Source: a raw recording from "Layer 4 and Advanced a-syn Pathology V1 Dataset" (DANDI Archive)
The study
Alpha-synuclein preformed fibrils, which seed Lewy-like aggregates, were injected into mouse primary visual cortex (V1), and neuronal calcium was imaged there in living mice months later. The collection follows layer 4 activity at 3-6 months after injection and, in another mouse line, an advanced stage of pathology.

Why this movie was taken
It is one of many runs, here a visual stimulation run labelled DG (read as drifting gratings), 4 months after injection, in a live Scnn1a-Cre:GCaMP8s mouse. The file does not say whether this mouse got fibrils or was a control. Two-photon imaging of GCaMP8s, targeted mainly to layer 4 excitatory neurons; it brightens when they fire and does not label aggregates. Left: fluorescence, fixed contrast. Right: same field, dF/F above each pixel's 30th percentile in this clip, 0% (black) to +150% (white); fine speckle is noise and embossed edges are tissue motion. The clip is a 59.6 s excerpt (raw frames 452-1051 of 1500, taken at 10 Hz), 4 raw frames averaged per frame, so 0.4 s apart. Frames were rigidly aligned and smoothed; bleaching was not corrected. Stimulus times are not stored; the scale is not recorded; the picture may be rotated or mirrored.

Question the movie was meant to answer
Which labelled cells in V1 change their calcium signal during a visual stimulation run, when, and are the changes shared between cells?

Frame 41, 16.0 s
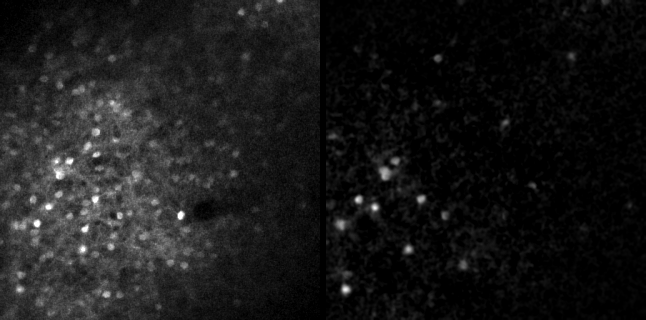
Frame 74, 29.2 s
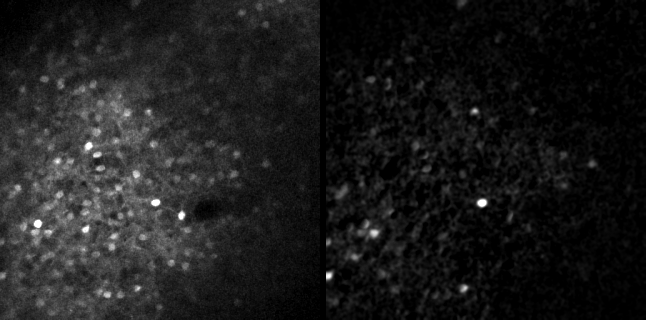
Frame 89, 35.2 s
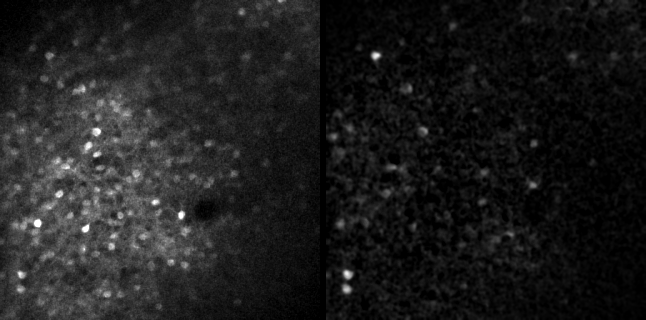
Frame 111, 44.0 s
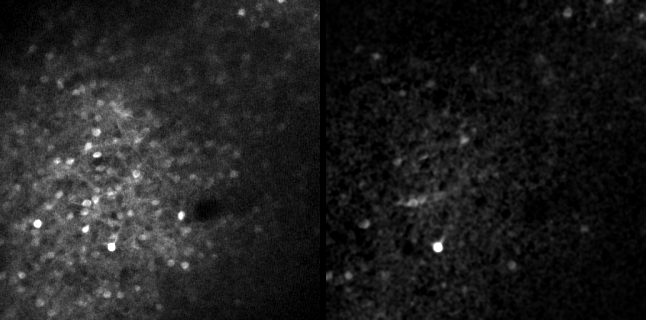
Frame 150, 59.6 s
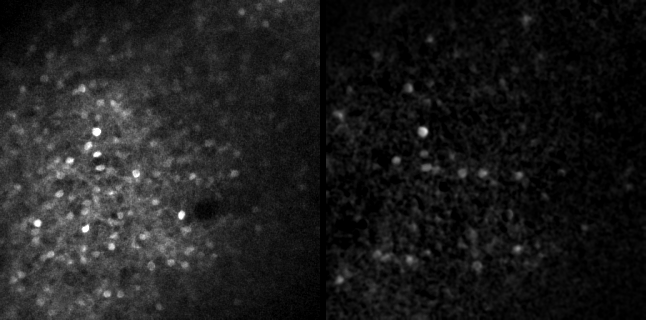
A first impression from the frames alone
Near-silent neuron switches on in one step, holds a plateau and ramps down over many seconds. Seen: it is near baseline for about 42 s, reaches the display ceiling within about 0.4 s, stays at or near it for about 6 s, then declines slowly to about 57 s, interrupted by the tissue displacement. Known: GCaMP8s decays in well under a second after firing stops, so the tail is far slower than the indicator. Inference: sustained high-rate firing that tapers, a plateau-like or hyperexcitable event, or slowed calcium extrusion. In a study of synuclein pathology a hyperexcitable cell matters, but this animal's treatment is unknown. The plateau is clipped, so its true shape is hidden.

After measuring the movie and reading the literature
One quiet neuron switches on for many seconds
In this one-minute excerpt, one nerve cell in mouse visual cortex was quiet for 42 seconds, became very bright within about 0.4 seconds and faded over about 15 seconds; long bright spells are common in these recordings, but a start this abrupt was seen in only this 1 of 347 active cells, and its cause is untested.

The deciding tests cannot be run: there are no spikes, stimulus times, behaviour, treatment or unclipped 10 Hz data. What follows is what one excerpt shows.

The event is real. One V1 neuron at baseline for 42 s goes from 12 to 213 of 255 display units in one 0.4 s frame. Soma and a process brighten together, only 5 of 186 regions rise appreciably and none comparably, and focus is normal at onset.

Its start is unusual, its length is not. A one-frame rise after silence followed by a bout of 8 s or more occurs in 1 of 347 active cells in six movies; with rises up to 0.8 s, in 4 of 347. Bouts of 8 s or more occur in 64 of 347 cells, in every movie.

The plateau is not settled. Both panels clip. A censored fit, accurate on synthetic clipping, shows a peak 1-3 s after onset and decline by 48 s. Never-clipped soma-edge pixels show a noisy broad top until about 47.5 s. A top lasting several seconds is supported, a flat one is not demonstrated. The 50-53 s dip is focus change.

Averaging four frames means the rise time is unresolved below 0.4 s. The excerpt covers 60 of 150 s, so silence before and lack of repeats apply only here. Baseline is each pixel's 30th percentile, safe for a cell active under a third of the clip. None of these creates the step; clipping exaggerates flatness.

Against sustained firing: bright cells here often fall slowly. Of 11 measurable, the median 70-35% fall is 2.0 s, two are slower than the target's roughly 4 s, and one takes 0.4 s. The tail therefore does not by itself rule out slow clearance or saturation. For it: signal stays high about 5 s, and late decline is faster than early. I favour tapering firing, as inference.

The trigger is unknown. Onset follows the clip's largest neuropil jump, but the cell is not part of a shared long episode. A 4 s neuropil rhythm exists in all six movies, strongest period in only four and second here; if it is the stimulus cycle, the bout outlasts three or four cycles.

Nothing links the event to synuclein. The nearest paper opened found larger transients with unchanged decay in PFF mice (PMC8643497). New here is one descriptive example. No source paper was found.

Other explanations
1. Intense short burst with slow clearance, buffering or indicator saturation. About 22%. For: bright cells in this clip commonly fall slowly (median 2.0 s); mouse 1149 falls are slower than mouse 1151's; the 8s and 8m variants saturate at smaller spike numbers than the jGCaMP7 sensors. Against: the fitted signal rises for up to about 3 s after onset and the late fall is faster than the early one. Saturation could flatten the early part, so this is not excluded.
2. Synuclein-related hyperexcitability or plateau potential. About 7%. For: context; larger transients in a PFF study; the one-frame step is rare (1 of 347). Against: treatment unknown, one event, long bouts in all four mice.
3. Motion, focus or display artefact for the onset. About 3%. Against: one soma plus a process, normal sharpness, neighbours unchanged. Motion does explain the 50-53 s dip, and clipping does exaggerate flatness.

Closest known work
Nearest: PMC8643497 (passages opened): striatal PFF seeding, S1 layer 2/3, GCaMP6s, awake. Same: PFF study, single-cell cortical calcium. It reports hyperreactivity and larger isolated transients, unaltered decay kinetics awake and under anaesthesia. Differs: population averages in S1, not one cell's step-on, many-second bout. It notes slower decay in an alpha-synuclein transgenic line (its reference 5, not opened). Left as new: only one descriptive example with an unusually abrupt start, not a mechanism or disease effect.
PMC10060165 (passages opened): same indicator, V1 gratings; 8s is fast-rise, slow-decay; half-decay 198 ms in a fly light assay. Its mouse V1 half-decay is in Fig. 3e, number not seen.
PMC8651654 (passages opened): hyperactive cells in awake APPPS1 mice, defined by rate (>4 transients/min), not one long event.
PMC5604087 (passages opened): brief (<200 ms) epileptiform events in some GCaMP6 lines, 0/7 in Scnn1a;Camk2a-tTA;Ai93. Brief and field-wide, unlike this.

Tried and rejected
- My first claim that the flat top is mostly clipping: narrowed. The censored fit supports it, unsaturated edge pixels show a broad top.
- My claim that the tail clearly exceeds the indicator: withdrawn to inference after the bright-cell test.
- Dip and rebound at 50-53 s as biology: rejected, matches focus change.
- Field-wide event: rejected for the step (5 of 186 regions rise), though neuropil rose just before.
- Unique duration: rejected (64 of 347 cells).
- Membership in a shared long episode: not supported.
- Recurrence of population patterns at longer lags, to detect an orderly stimulus sequence: none within 48 s; not excluded.
- GCaMP epileptiform events: brief and field-wide, do not fit.
- Same neuron in rec_16238874 or rec_16238885: fields viewed, no identification made.

